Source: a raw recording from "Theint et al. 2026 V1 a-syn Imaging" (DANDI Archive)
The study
Lewy body dementias involve alpha-synuclein aggregates in cortical neurons and impaired visual perception. The authors inject primary visual cortex (V1) of Thy1-jRGECO1a mice with alpha-synuclein pre-formed fibrils, which seed aggregates, or with a control solution, and image the awake, head-fixed mice through a cranial window over the following months.

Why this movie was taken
It is one of many recordings of spontaneous and visually evoked activity, not chosen for what it shows. Here the mouse faces a black screen, 2 months after injection; the file does not say which injection it got. Upper layers of V1 are filmed. Left: jRGECO1a fluorescence, brighter when neurons and their processes fire; aggregates are not reported. Right: the same field as rise above each pixel's 30th percentile in this clip (dF/F, black 0% to white +109%), smoothed; faint flickering grain is photon noise. It is a 59.6 s excerpt of a longer recording: 150 frames, 0.4 s apart, each averaging 4 raw frames. Pixels are 1.1 µm, each panel about 410 µm wide. Frames were rigidly aligned; motion in depth and bleaching are uncorrected. No stimulus times are given.

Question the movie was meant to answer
Which cells or processes change in brightness without visual stimulation, how often, and are they active separately or together?

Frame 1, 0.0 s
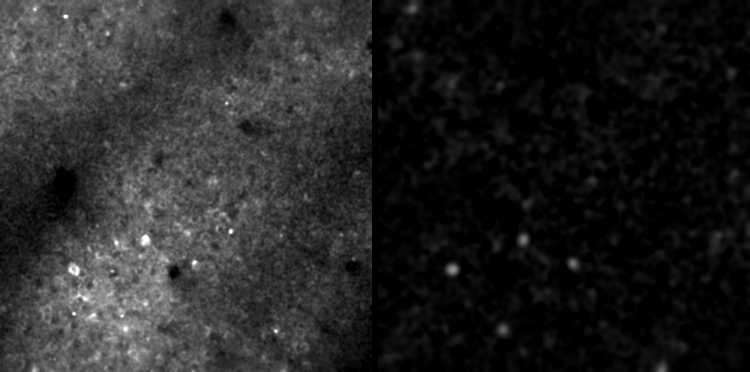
Layer 2/3 pyramidal neurons of V1 are probably the main cells here, embedded in a felt of dendrites and axons, the neuropil. When such a neuron fires, voltage-gated channels admit calcium, which binds jRGECO1a and brightens it. In Thy1-jRGECO1a mice this signal halves in about 0.11-0.18 s after visually evoked firing (PMC6181368), so each 0.4 s frame reports recent firing, not single spikes. Even without visual input, awake V1 is kept active by recurrent, thalamic and neuromodulatory drive linked to arousal and movement. The recording asks which cells fire under these conditions, and whether alone or together. In other work, seeded alpha-synuclein aggregates disturb synapses and excitability, but this mouse's injection is unknown.

At this moment activity is sparse. Four separated sources stand above their own baselines: a ring-shaped soma, its nucleus largely free of indicator, a compact, probably somatic profile nearby, and two smaller profiles that may be somata cut off-centre or dendrites in cross-section. The neuropil between them stays near baseline, arguing against a population-wide event. Several other bright puncta show little rise; they may be jRGECO1a accumulated in lysosomes, which is known for this indicator in V1 (PMC4846379), or autofluorescent material. Blood vessels exclude the indicator and leave dark holes; the broad dark diagonal band is probably the shadow of an overlying vessel. One frame cannot tell whether the four sources are just starting or already decaying.

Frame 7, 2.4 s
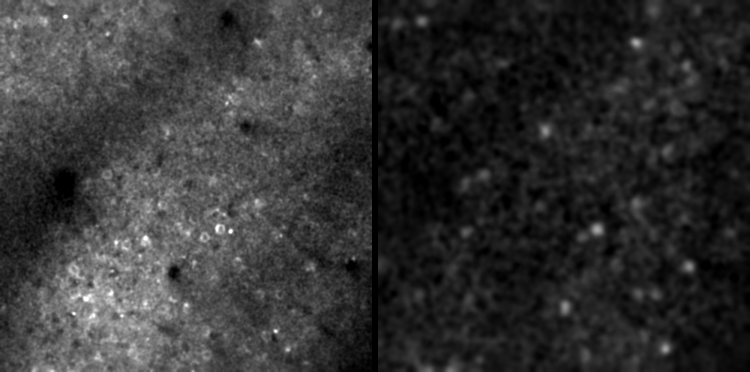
Firing passes from one small set of neurons to another, then the whole field takes part weakly. The compact soma was still rising at the start: it peaked at 0.4 s together with a neighbour, while the ring-shaped cell dimmed, and by 0.8 s all were near baseline. Such brief transients suggest short spike bursts, with calcium then pumped out and released by jRGECO1a. A different pair of adjacent ring-shaped somata brightened together at 2.0 s and is already fading, whereas a small source lower in the field has stayed raised since about 1.2 s, suggesting repeated firing.

Now several scattered sources are active and the neuropil between them has risen by about 10% across the field, so dendrites and axons probably share a common input, perhaps linked to arousal or movement, that drives only a few somata here to fire strongly. The bright puncta do not brighten with it, which argues against a change in illumination or detection. One neighbouring pair does not establish a direct connection.

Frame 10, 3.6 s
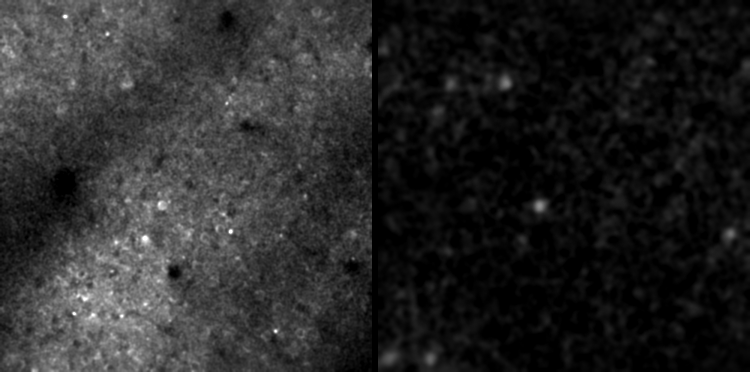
The shared rise in the neuropil subsides while individual neurons keep firing in turn, so a few cells can be strongly active without the surrounding dendrites and axons brightening together. The neuropil is still slightly raised at 2.8 s, when a previously quiet ring-shaped soma gives the strongest response, then loses most of it within 0.4 s. A compact, probably somatic profile starts at 2.8 s, peaks at 3.2 s and is nearly back to baseline now, as a nearby ring-shaped soma, weakly raised since 2.8 s, reaches its strongest signal. Two sources across the vessel shadow also rise now.

The brighter member of the earlier pair fades over more than a second, slower than the 2.8 s cell, probably because it fired further spikes or took in more calcium. The steady punctum beside it still barely changes. The staggered peaks probably reflect each neuron's own mix of inputs; at 0.4 s sampling, they do not show that one cell drives the next.

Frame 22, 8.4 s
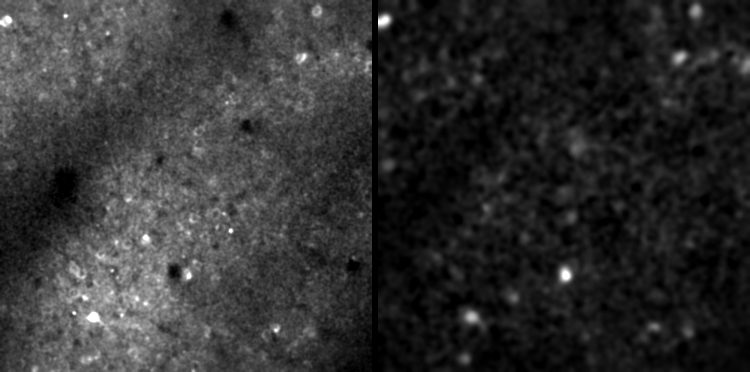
V1 goes from near silence to a strong coactivation. The ring-shaped cell active at 3.6 s peaks at 4.0 s and is back to baseline by 4.8 s, while the neuropil stays slightly raised to 5.2 s. Dendrites and axons can thus carry weak shared activity, perhaps partly subthreshold or from cells outside this plane, that recruits few somata here. A soma near the central vessel then fires for a single frame at 5.6 s, and at 6.0 s two somata beside the vessel shadow, about 45 µm apart, are active together; one drops out by 6.8 s, while the other peaks at 6.4 s and stays strong against quiet neuropil, probably because it fired further spikes.

At 7.6 s almost everything is at baseline except a soma beside a vessel, which is just starting to rise. By 8.0 s that cell fires strongly, and by 8.4 s it is joined by somata hundreds of micrometres apart and by raised neuropil. Such scattered, near-simultaneous recruitment suggests a common input, perhaps arousal or movement, rather than spread from cell to cell. Resting structure and vessels keep their outlines, so motion in depth is an unlikely explanation.

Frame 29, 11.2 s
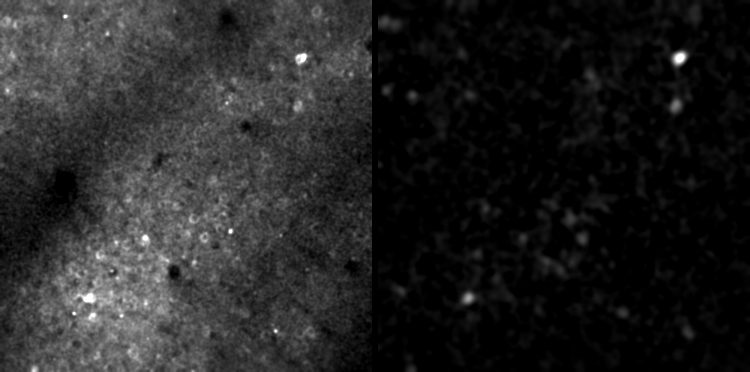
The coactivation peaks within another half second, then breaks up into isolated firing. At 8.8 s some fifteen somata on both sides of the vessel shadow are active at once, more than unrelated firing at these cells' own rates would produce, and the neuropil is about 10% above baseline. Most of these cells are still active at 9.2 s, but membership keeps turning over: two somata far apart peak then, others drop out, and at 9.6 s a local cluster of three comes up as a lower-right soma strengthens. A shared depolarising drive, probably tied to arousal or movement, could raise firing probability while each cell's own inputs set its timing.

The vessel-side soma stays strong from 8.0 to 9.2 s, then fades over about a second, much slower than this indicator's own decay in these mice (PMC6181368), so it probably kept firing at a falling rate. By 10.4 s the neuropil is subsiding, yet the lower-right soma remains bright.

From 10.8 s an upper-right soma that took part in the event fires again, more strongly, with a weaker neighbour at 11.2 s, and one member of the cluster re-brightens. The same neurons can therefore be active both within a widespread event and against quiet neuropil.

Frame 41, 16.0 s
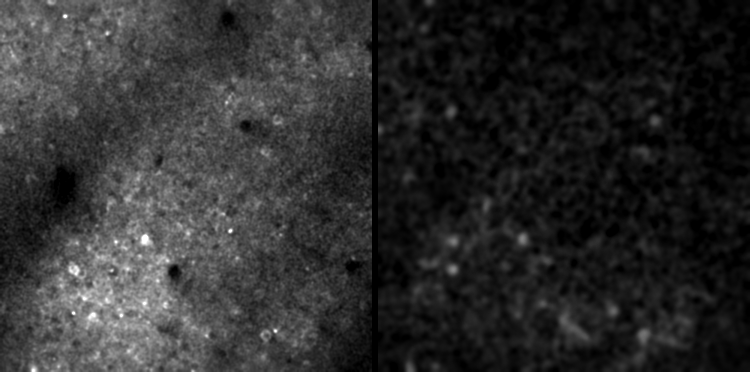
V1 returns to near silence by 12.4 s, then a few neurons fire repeatedly against mostly quiet neuropil. The strong soma seen at 11.2 s has mostly decayed by 12.0 s, fires again by 13.2 s and loses most of that signal by 14.4 s, consistent with two separate spike bursts. A ring-shaped soma below the vessel shadow, weakly active since 12.4 s, does the same at shorter intervals: it is bright at 14.4 s, loses about half its signal by 14.8 s, is bright again at 15.2-15.6 s and halves by 16.0 s. A compact soma starts at 14.8 s and peaks alongside it at 15.2 s. Their overlap could reflect shared input but does not show a connection.

Now these somata fade while the neuropil rises, by about 7-9% in the lower field and less in the upper right, and elongated streaks low in the field may be active dendrites or axons. Two other ring-shaped somata also become clearer. Resting structure outside the active cells is unchanged, so this rise is probably calcium in processes rather than motion, perhaps input that reaches the lower field most strongly.

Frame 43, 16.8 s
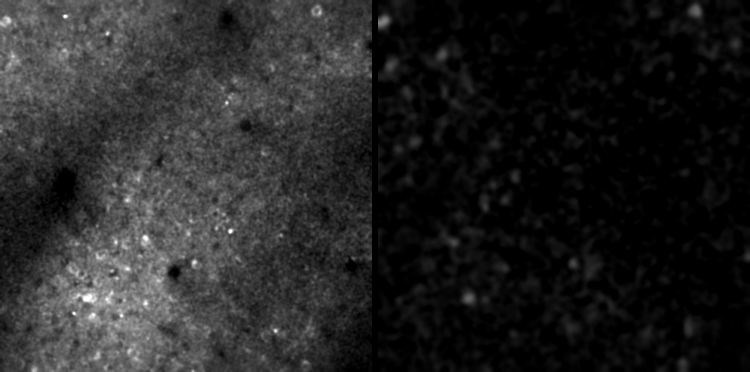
The widespread rise collapses within about 0.4 s, and a different set of somata is left active. At 16.4 s the neuropil is still raised, especially in the lower field, although the elongated streak has faded. By 16.8 s most of the neuropil is near baseline.

The somata change just as fast. A compact profile beside the vessel shadow peaks at 16.4 s and is mostly gone by 16.8 s. A ring-shaped soma in the lower field, raised at 16.0 and 16.4 s, loses most of its signal by 16.8 s, while the punctum beside it stays bright. Meanwhile, two somata far apart near the upper edge stand out, and one in the lower field, which began at 16.4 s, remains active.

This turnover probably reflects brief, cell-specific bursts as a shared drive wanes. Losing most of a signal between frames is expected here: in other Thy1-jRGECO1a mice the fluorescence halves in under 0.2 s once firing stops (PMC6181368). Vessels and resting structure hold their usual appearance, so motion in depth is not needed to explain it.

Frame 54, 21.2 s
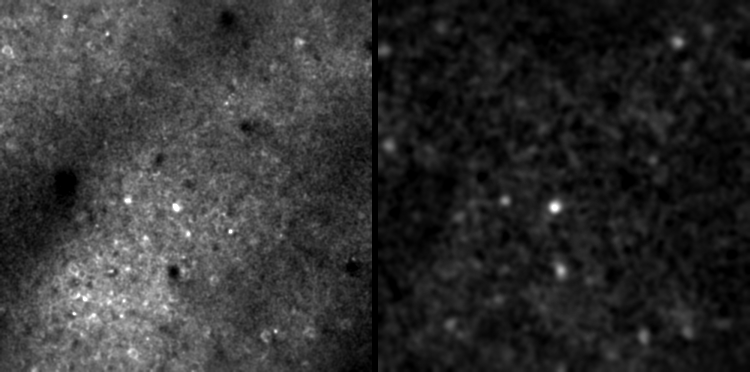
V1 goes from near silence to a second, smaller coactivation, then back to a few cells, and finally to a rise of the neuropil itself. At 17.6 s only a few somata are weakly raised, including a ring-shaped cell in the lower field. By 18.4 s that cell fires strongly with somata on both sides of the vessel shadow, and the upper neuropil rises too. Such distant recruitment again suggests common input, but the neuropil gains only about 3-4%, and most members are near baseline by 19.2 s, so this event is smaller and briefer than the one at 8.8 s. The brightest upper-right soma outlasts it, then fades by 19.6 s.

Somata close to that cell, but at distinct positions, are active at 20.4 and 21.2 s, so neighbours need not fire together. A compact central soma begins by 20.4 s and is strongest now, while a compact member of the 18.4 s event brightens again and a profile lights up at the rim of the central vessel. The neuropil is also raised across the field, by about 9%, with very few somata firing strongly. Bright puncta do not follow it, which argues against a change in illumination; the shared input is probably carried by axons and dendrites more than by somata in this plane.

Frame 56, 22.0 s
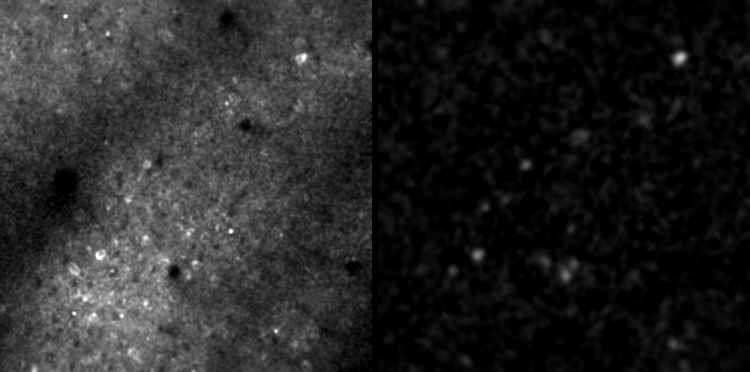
The shared neuropil signal wanes and firing moves to a different, sparse set of neurons. The compact central soma loses about a third of its signal by 21.6 s while its compact neighbour stays raised. By 22.0 s both are near baseline, so their bursts overlapped but were not identical in time course.

In the upper right, the soma active at 21.2 s fades as one about 20 µm away, the brightest member of the 18.4 s event, fires again: it rises at 21.6 s and is the strongest source at 22.0 s. Such a handover between neighbours more likely reflects separate inputs than the firing of one compact local group. A ring-shaped soma in the lower left, another member of the 18.4 s event, also fires now against near-baseline neuropil. Both cells thus take part in a group event and then fire in sparse company.

The profile at the rim of the central vessel fades, and several somata around that vessel are weakly raised, including a ring beside it. Resting structure is otherwise unchanged, so these are probably weakly firing perivascular neurons.

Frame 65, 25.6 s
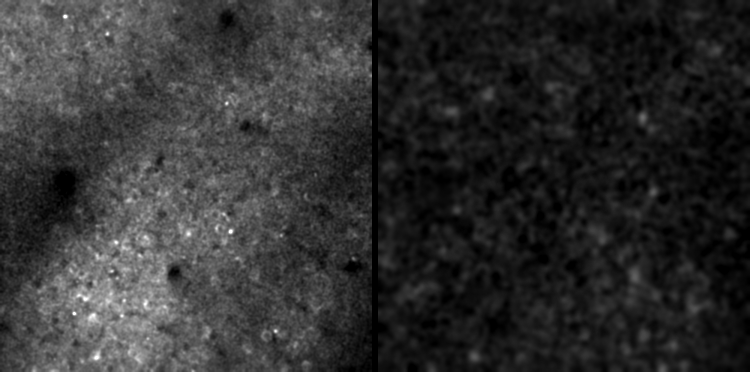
V1 dissociates here: brief somatic firing passes between scattered cells, while the neuropil rises and falls largely without them. At 22.4 s the upper-right soma is fading as an upper-left soma and others in the lower right fire against quiet neuropil; most are near baseline by 23.2 s, leaving a small central group. The neuropil rises across the field at 24.0 s with only a few somata, falls at 24.4 s and is near silent by 24.8 s, when almost the only activity comes from adjacent lower-right sources, including where a soma fired at 22.4 s.

Now the neuropil is raised again, by about 9%, with no strongly active soma. Such rises are probably calcium in axons and dendrites of cells outside this plane. A change in illumination or detection would have brightened everything in proportion, but the bright puncta stay within a few per cent of their usual level.

At 24.4 s a soma about 25 µm from the centre of the central vessel fires for a single frame. It is a different profile from the one at the vessel's rim at 21.2 s, so several neurons around this vessel are active at different times.

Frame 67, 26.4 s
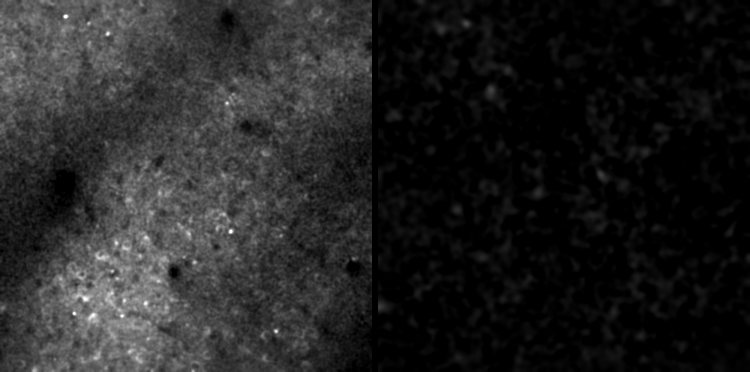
The broad neuropil rise halves within 0.4 s and is gone by 0.8 s, and a few scattered cells stand out briefly before almost all activity disappears. At 26.0 s a compact, probably somatic profile near the right-hand vessel, weak at 25.6 s, gives the strongest signal, while two sources left of centre brighten against quieter neuropil. By 26.4 s the right-hand profile is undetectable and the other two are near baseline, consistent with brief firing in only a few cells.

This near silence appears to be neural. The ring-shaped soma beside the lower-right punctum, about 30% above baseline at 25.6-26.0 s, falls to about 10% but keeps its outline, and resting structure across the field is as sharp as usual. Cells here can lose most of a transient between two frames because the indicator clears quickly, so the transients probably ended with the spikes rather than being cut short by a shift in depth.

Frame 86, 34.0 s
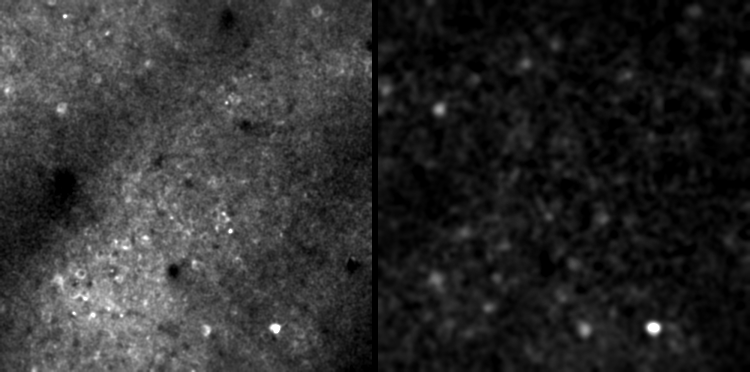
V1 alternates between near silence and sparse but very strong firing, then enters another broad, weak coactivation. Single somata on the right fire strongly for one frame each at 27.2 and 28.0 s, and at 27.6 s a lower-left soma fires while the neuropil is slightly raised. By 28.8 s the lower-left soma has faded, and a neighbour roughly 35 µm away gives one of the strongest responses so far against quiet neuropil, so a large spike burst in one cell need not accompany population activity. That signal is mostly gone 0.4 s later, as expected if firing simply stopped. At 30.4 s a loose central group is active with raised upper-left neuropil. By 31.6 s nearly everything has returned to baseline, and 32.8 s adds only faint sources.

A lower-right soma starts firing at 33.6 s and is very strong now, with a weaker source about 75 µm away, a soma beyond the vessel shadow, and neuropil raised by about 7%. This again suggests shared input with unequal recruitment. The strong response engulfs a previously steady punctum, so that punctum probably lies in or over an excitable cell.

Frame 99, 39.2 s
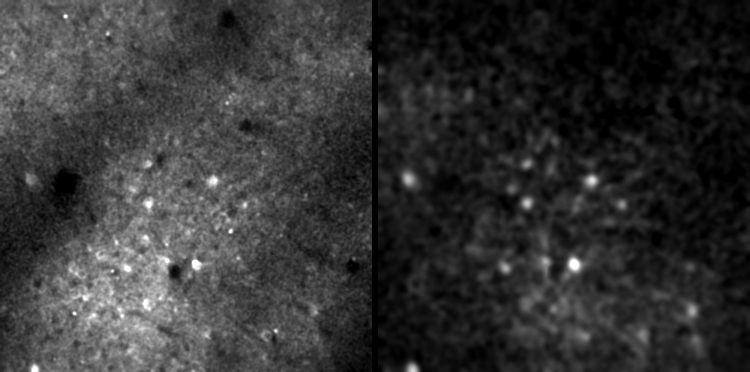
V1 passes through sparse firing and near silence into another broad coactivation, this time with slight tissue movement. The strong lower-right response is mostly gone by 34.8 s, leaving a weak, curved rim of signal beside the persistent punctum, as expected of a soma that fired a brief burst. A few scattered somata are active at 35.6 s. By 36.8 s an upper-left soma fires strongly while the neuropil is raised, but both have faded by 37.6 s.

At 38.4 s a soma at the lower edge is bright and a ring-shaped one near the central vessel is weakly raised. At 38.8 s a soma right against that vessel fires strongly with a central one, against quiet neuropil. Only now does the neuropil rise, by about 10% and most in the lower field, and many compact profiles and streaks, possibly dendrites, join. Somatic firing therefore preceded the wider event. The vessel in the shadow changes outline in the same frame, so the cortex probably moved slightly, but resting structure elsewhere keeps nearly all its contrast, and motion is unlikely to account for most newcomers. Animal movement could do both, although in other work locomotion excites V1 pyramidal cells mainly during visual stimulation and hardly in darkness (PMC5030095).

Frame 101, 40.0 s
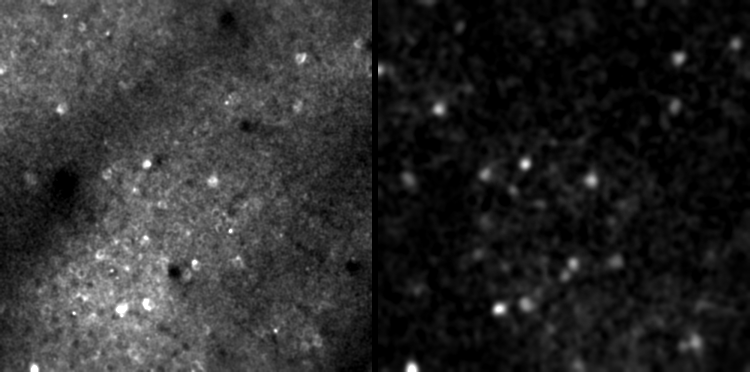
The broad coactivation changes character: the neuropil falls, though it stays raised in the lower right, while somata hundreds of micrometres apart, on both sides of the vessel shadow, are active together. The neuropil and streaks weaken from 39.6 s, when an upper-right ring-shaped soma fires. By 40.0 s it is still active, joined by upper-left and lower-right somata and a very bright lower-left cell beside a weaker neighbour. About a dozen sources stand out, slightly more than unrelated firing should produce, so the spread suggests common input, although the sources need not have fired simultaneously.

Participation is unequal. The lower-edge soma stays strong and a compact central one brightens, while the soma near the central vessel, strongest at 39.2 s, loses much of its signal as its neighbour against the vessel starts to rise again. A compact central profile active since 38.8 s drops out by 39.6 s.

The vessel in the shadow is only partly back to its usual outline, so the tissue is probably still slightly displaced. Resting structure elsewhere is nearly intact, and a small displacement would not itself lift cells far above baseline, so the strong new signals more likely reflect firing.

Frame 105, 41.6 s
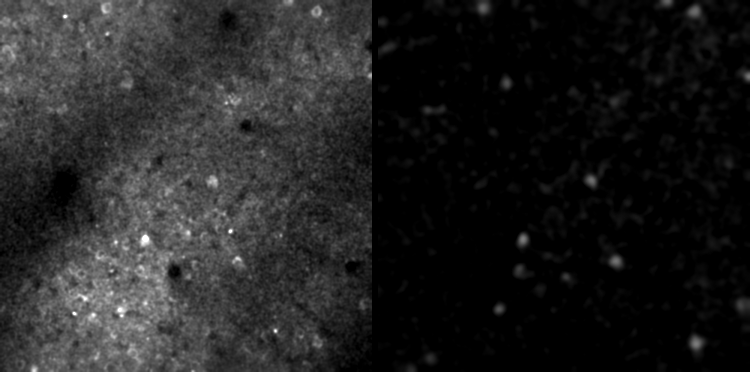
The broad event breaks up, and the lower-central field then builds a second, more local coactivation against quiet neuropil. By 40.4 s most of the distant members have faded, while the soma against the central vessel brightens as its neighbour fades, then declines over about a second. Two other somata then climb together from 40.4 to 41.2 s. The very bright lower-left cell, which had lost nearly half its signal by 40.4 s, climbs with them, and a ring-shaped soma joins at 41.2 s. The lower-left cell's two peaks suggest separate spike bursts, and the parallel rise of cells tens to over a hundred micrometres apart suggests a shared drive limited to this region.

By 41.6 s all of them have dropped sharply together, to less than half, while a lower-right soma brightens and rings near the upper edge remain raised. Vessels and resting structure look as usual, so the drive probably ended for all these cells at about the same time: jRGECO1a in Thy1 mice halves in under 0.2 s once firing stops (PMC6181368), fast enough for such a fall between two frames. The earlier, staggered fades would then reflect cells that stopped firing one by one.

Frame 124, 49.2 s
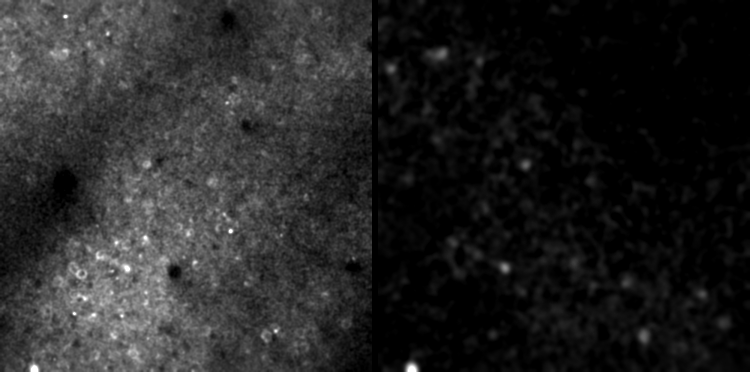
V1 returns to sparse firing in which single somata give very strong responses that need not accompany neuropil activity. At 42.4 s the soma against the central vessel fires strongly; as it decays at 42.8 s, a ring-shaped soma right beside the steady punctum right of centre fires strongly for one frame, with slightly raised neuropil. The cells that fell together at 41.6 s stay low.

By 44.0 s the strong cell is at baseline, and weak neuropil activity continues through 45.6 s with few active somata, one of them strong at 45.2 s. At 46.4 s the vessel-side soma fires very strongly again, is still bright at 46.8 s against near-silent neuropil, then fades over about a second as two neighbouring central somata rise weakly. This cell therefore fires repeatedly, once with the group and otherwise almost alone.

From 48.8 s a soma at the lower edge, quiet at 48.0 s, is the brightest source. Scattered weaker somata join it, including the ring beside the lower-right punctum. The neuropil, raised by up to 6% in the lower right at 48.8 s, is already weaker now, and the upper right stays at baseline. This is a weak, regional rise, perhaps an input that reaches only part of the field.

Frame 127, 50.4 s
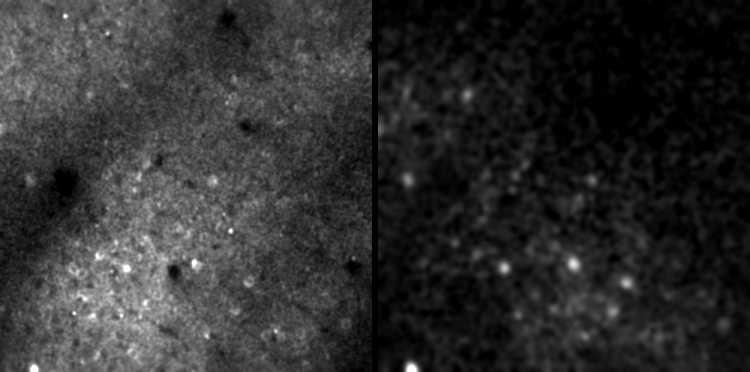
The weak regional rise fades, and a stronger one forms about a second later with partly different members. By 49.6 s the neuropil is near baseline, most scattered somata have weakened, and the lower-edge soma has dimmed. A compact lower-left source stays raised throughout, suggesting sustained calcium entry. At 50.0 s a central compact profile and a soma against the central vessel appear. By 50.4 s both have faded while a cell about 15-20 µm from the latter becomes much brighter, another handover between neighbours there.

The lower-edge soma rebrightens, probably through further spikes. A ring-shaped soma right of the vessel, weak at 49.2 s and lost at 50.0 s, now fires strongly with cells beyond the vessel shadow, and the neuropil rises by about 7-11% except in the upper right, where it hardly changes.

The ring beside the lower-right punctum fades between 49.2 and 50.0 s as expected of a brief burst, but keeps its outline. Resting structure is intact at 50.0 s and loses only a few per cent of its contrast now, so tissue motion does not clearly precede this rise and is too small to explain it.

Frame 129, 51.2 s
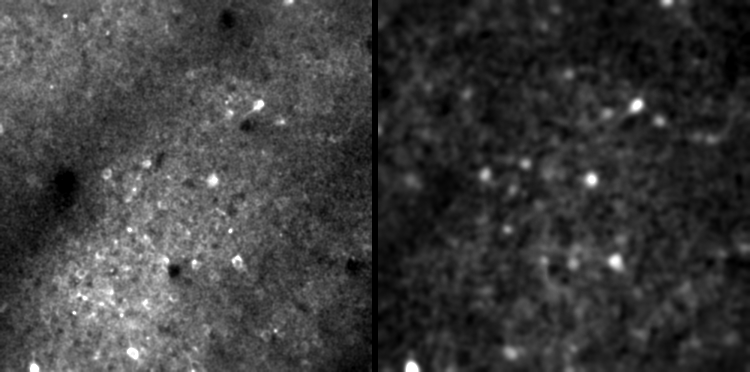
The regional rise spreads into the strongest shared event of the clip, this time including the upper right. At 50.8 s there is no lull in the neuropil, which stays about 7% above baseline and gains slightly in the upper left and upper right, but the somata turn over: the cell near the central vessel and the compact lower-left source weaken, and the ring right of the vessel loses about half its signal. By 51.2 s the neuropil is about 15% above baseline, roughly equally in all quarters of the field, and scattered somata stand out, some very strongly. The lower-edge soma is bright throughout, probably from continued firing. A shared input that reaches the whole field now seems likely.

Several newcomers are supported as firing. A central ring, weakly raised from 50.4 s, brightens in place, and the cell roughly 25-30 µm from the weakened ring occupies the position of one that climbed with the lower-central group at 41.2 s. An upper-right soma with a process appears within 0.4 s. The vessel in the shadow changes outline in the same frame, so the cortex probably moved slightly as the event peaked; this may have brought some newcomers into view but would not raise neuropil everywhere.

